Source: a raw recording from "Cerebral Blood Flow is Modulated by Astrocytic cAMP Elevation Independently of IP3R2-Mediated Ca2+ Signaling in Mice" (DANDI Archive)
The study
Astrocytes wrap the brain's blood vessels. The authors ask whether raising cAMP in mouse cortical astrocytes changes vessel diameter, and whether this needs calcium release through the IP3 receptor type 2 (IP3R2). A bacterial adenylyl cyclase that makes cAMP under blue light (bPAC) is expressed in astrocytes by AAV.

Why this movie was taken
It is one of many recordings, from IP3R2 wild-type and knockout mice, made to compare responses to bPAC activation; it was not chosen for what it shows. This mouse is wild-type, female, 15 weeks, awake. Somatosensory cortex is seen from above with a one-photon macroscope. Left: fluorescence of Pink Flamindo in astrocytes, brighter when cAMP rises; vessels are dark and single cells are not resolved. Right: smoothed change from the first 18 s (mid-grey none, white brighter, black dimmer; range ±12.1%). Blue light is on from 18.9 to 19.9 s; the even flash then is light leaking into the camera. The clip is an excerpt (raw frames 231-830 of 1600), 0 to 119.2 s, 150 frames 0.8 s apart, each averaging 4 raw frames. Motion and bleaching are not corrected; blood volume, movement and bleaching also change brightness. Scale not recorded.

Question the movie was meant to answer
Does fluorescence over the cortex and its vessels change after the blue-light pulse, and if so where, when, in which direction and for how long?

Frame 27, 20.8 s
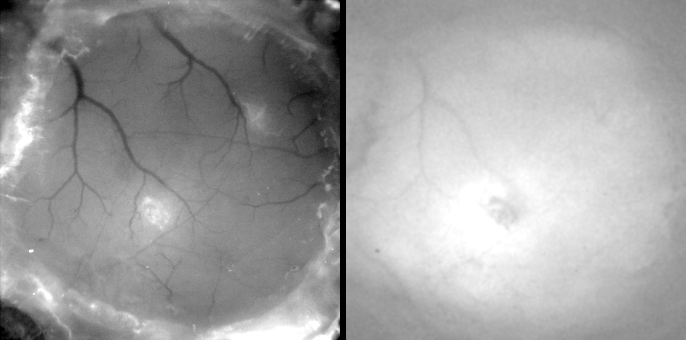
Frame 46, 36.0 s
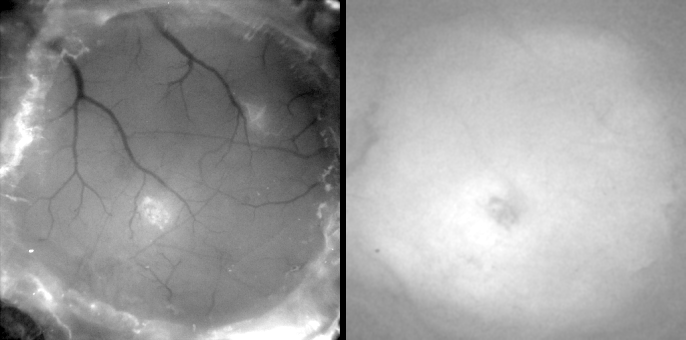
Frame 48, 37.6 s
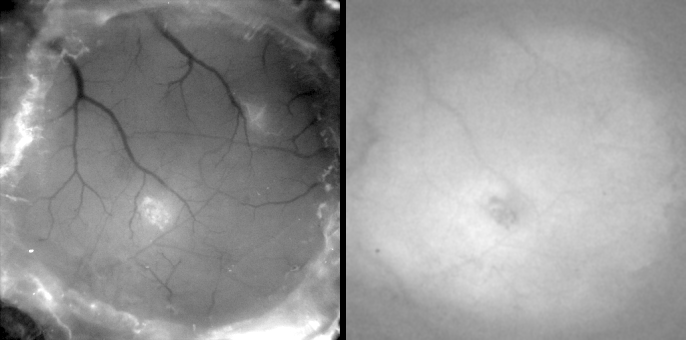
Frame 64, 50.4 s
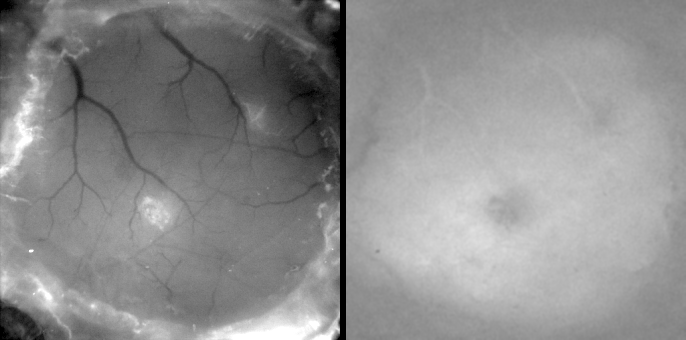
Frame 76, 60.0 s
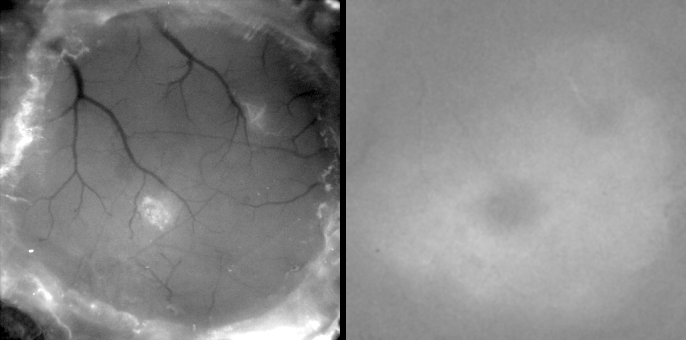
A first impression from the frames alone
The deficit at the patch changes from a textured core into a smooth, wider zone that loses its signal early. Seen: at 20.8-44 s the deficit copies the speckled patch core. From about 47 s a soft, round zone wider than the core appears, extends mainly past the side where the long branch ends, widens until about 70-76 s, and then merges into the dimming cortex. Inference: two processes overlap. Cyclic AMP-insensitive glow would give a fixed textured deficit, but not a smooth one that grows after the plateau. The later zone suggests faster cAMP clearance or shorter synthesis in astrocytes around the probable injection site. Reactive astrocytes, PKA-driven phosphodiesterase feedback where cAMP rose most, or less bPAC are possible. If bPAC is densest here, slower decay would be the simpler expectation, so the early loss is unexpected. Blue-light-driven sensor photochemistry or sensor saturation that varies in space could mimic part of it.

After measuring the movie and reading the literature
CAMP glow fades first around some bright patches
After one blue flash makes mouse cortical astrocytes produce the messenger cAMP, the sensor's glow fades a few seconds earlier in fixed discs around three brightly labelled patches (two in one mouse, one in another) than in nearby cortex; why it does so was not tested.

The cause is untested. What can be counted is this: three bright patches, in 2 of 5 mice, lose the cAMP-sensor signal earlier than their surround; a fourth bright patch, in another mouse, does not clearly do so.

A one-second blue flash makes astrocytes produce cAMP, and the sensor brightens across the window. The reader saw a dark textured spot on a bright patch become a smooth, wider hole. Both are in the pixels, and they differ in kind.

The early spot is mostly arithmetic. In counts the core rises almost as much as its surround (651 against 675), divided by a baseline about 19% brighter.

The late hole is not arithmetic. After normalisation, half-fall comes 4 s earlier in the core than at 40-70 px. With the window's gradient subtracted, the fraction left is 0.086 below the surround, outside 150 random sites. It survives four ways of setting the reference levels, and a blind scan ranks this patch and a second one in the same window as the two deepest places. Both recur in a second recording, whose late map correlates 0.90 with this one. The shortfall, about 1% of baseline, is about ten times ordinary fluctuation.

The hole seems to widen, from 18 to 43 px. In normalised signal the step stays at 38-46 px, and a fixed map of decay times gives much of the widening, though not exactly. A place with a shorter response is being uncovered, rather than a front advancing.

Is the cAMP cleared faster? That cannot be told. A time shift (less cAMP made, hidden by a saturating or denser sensor) and a faster clock fit equally well. I first took the rise to be higher at all three sites; against random places this holds only for the oval patch in the second mouse, while the main patch is simply unchanged. On the large scale, duration follows the blue-light leak in this mouse (rho 0.86), though only 0.05-0.58 in others. A lower local light dose beneath an opaque patch therefore remains a serious rival, even though the leak there is brighter, not dimmer. A stimulus-locked change in blood volume or pH is also open. That the patches are injection sites is a guess; the record does not say.

The source paper could not be read. The sensor paper shows that light duration sets response duration in cultured cells, and striatal neurons differ in cAMP decay through phosphodiesterases. New here is only the fixed, patch-centred disc in living cortex. Pooling a window mixes such sites. A blue-dose series with and without a phosphodiesterase inhibitor would decide.

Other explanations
(a) Less cAMP made in the disc, masked at the plateau by a near-saturated or denser sensor (about 35%, including an optical shadow from opaque bone, dura or scar over the patch). For: sensor Kd 7.2 uM; shift fits as well as scale; in the main window the late fraction follows the blue-light leak (rho 0.86, 0.76 in the second recording) and not absolute dF (rho 0.00). Against: the leak is brighter, not dimmer, at P1 (+28%) and P2 (+8%), though reflection could coexist with shadow below; leak maps are contaminated by reflectance and by the response; rho is only 0.05-0.58 in other mice.
(b) Stimulus-locked local blood-volume or pH change (about 12%). The missing signal is 1.0-1.2% of F0 at 56-68 s and 0.5% at 80 s; core-minus-ring SD is 0.065% before the flash and 0.11% late, so ordinary fluctuation is too small, but no blood-volume or pH channel exists.
(c) Fixed cAMP-insensitive glow (<5% for the late zone; main cause of the early texture): it cancels in normalised traces, which still differ.
(d) Motion, display clipping, bleaching, averaging or excerpting (<3%): see tried_and_rejected.
(e) Blue-driven sensor photochemistry (<5%): cells with Pink Flamindo alone showed little increase.

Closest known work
Nearest opened: PMC5544736 (passages): Pink Flamindo with bPAC in HeLa cells, where amplitude and duration depend on blue-light duration; Kd 7.2 uM; separate in vivo astrocyte imaging. Same sensor and enzyme; differs: no spatial map of decay in cortex.
PMC3831346 (passages opened): in striatal neurons, cAMP transients recover faster in D1 than D2 cells with similar synthesis rates, and IBMX removes the difference. Same kind of idea (local decay set by phosphodiesterases); differs: neurons, forskolin, no patch.
PMC10487464 (passages): astrocyte optogenetics under thinned skull with a blue LED; Gq and vessels, no cAMP.
PMC12554215 (one passage search): red-light cyclase in cortical astrocytes; no cAMP decay passage found.
PMC4298566 (passages): bPAC in sperm; no spatial decay.
PMC5872356 and PMC7374828 (abstracts only): PDE4 in heart; cortical astrogliosis after ATP injection.
Left as new: a fixed, patch-centred disc of earlier cAMP-sensor loss in astrocytes in vivo, seen at 3 sites in 2 mice.

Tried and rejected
Moving front: not supported. Fixed glow as cause of the late zone: rejected. Motion: at most 0.1 px. Processing: averaging 4 raw frames (0.8 s) and resizing cannot make a local t50 difference of 2-6 s; my 2.5 px smoothing and the 5-frame median are the same everywhere; the excerpt's end level does not matter in sign, since pre-flash zero gives -0.15 (P1), -0.10 (P2) and -0.089 (oval). Very slow recovery after 119 s is outside the clip.
My own earlier claim that the rise is higher at all three sites: withdrawn; against a random-site null it holds for one.
General rule 'brighter or stronger means earlier loss': not supported; high-pass correlations of late fraction range from -0.07 to 0.47 with F0 and -0.03 to 0.48 with absolute dF.
Shift against scale: inconclusive.
Other spots (two bottom patches in 16130298, -0.022 and +0.013; two in 16130279, +0.017 and -0.021; one in 16130282, -0.024): none below the 1% null level.
Right-hand late zone as regional biology: a similar gradient appears in all mice (late-map r 0.73-0.92 with main), so a shared light gradient is simpler.
Limits: random sites and grid sites overlap and are not independent.

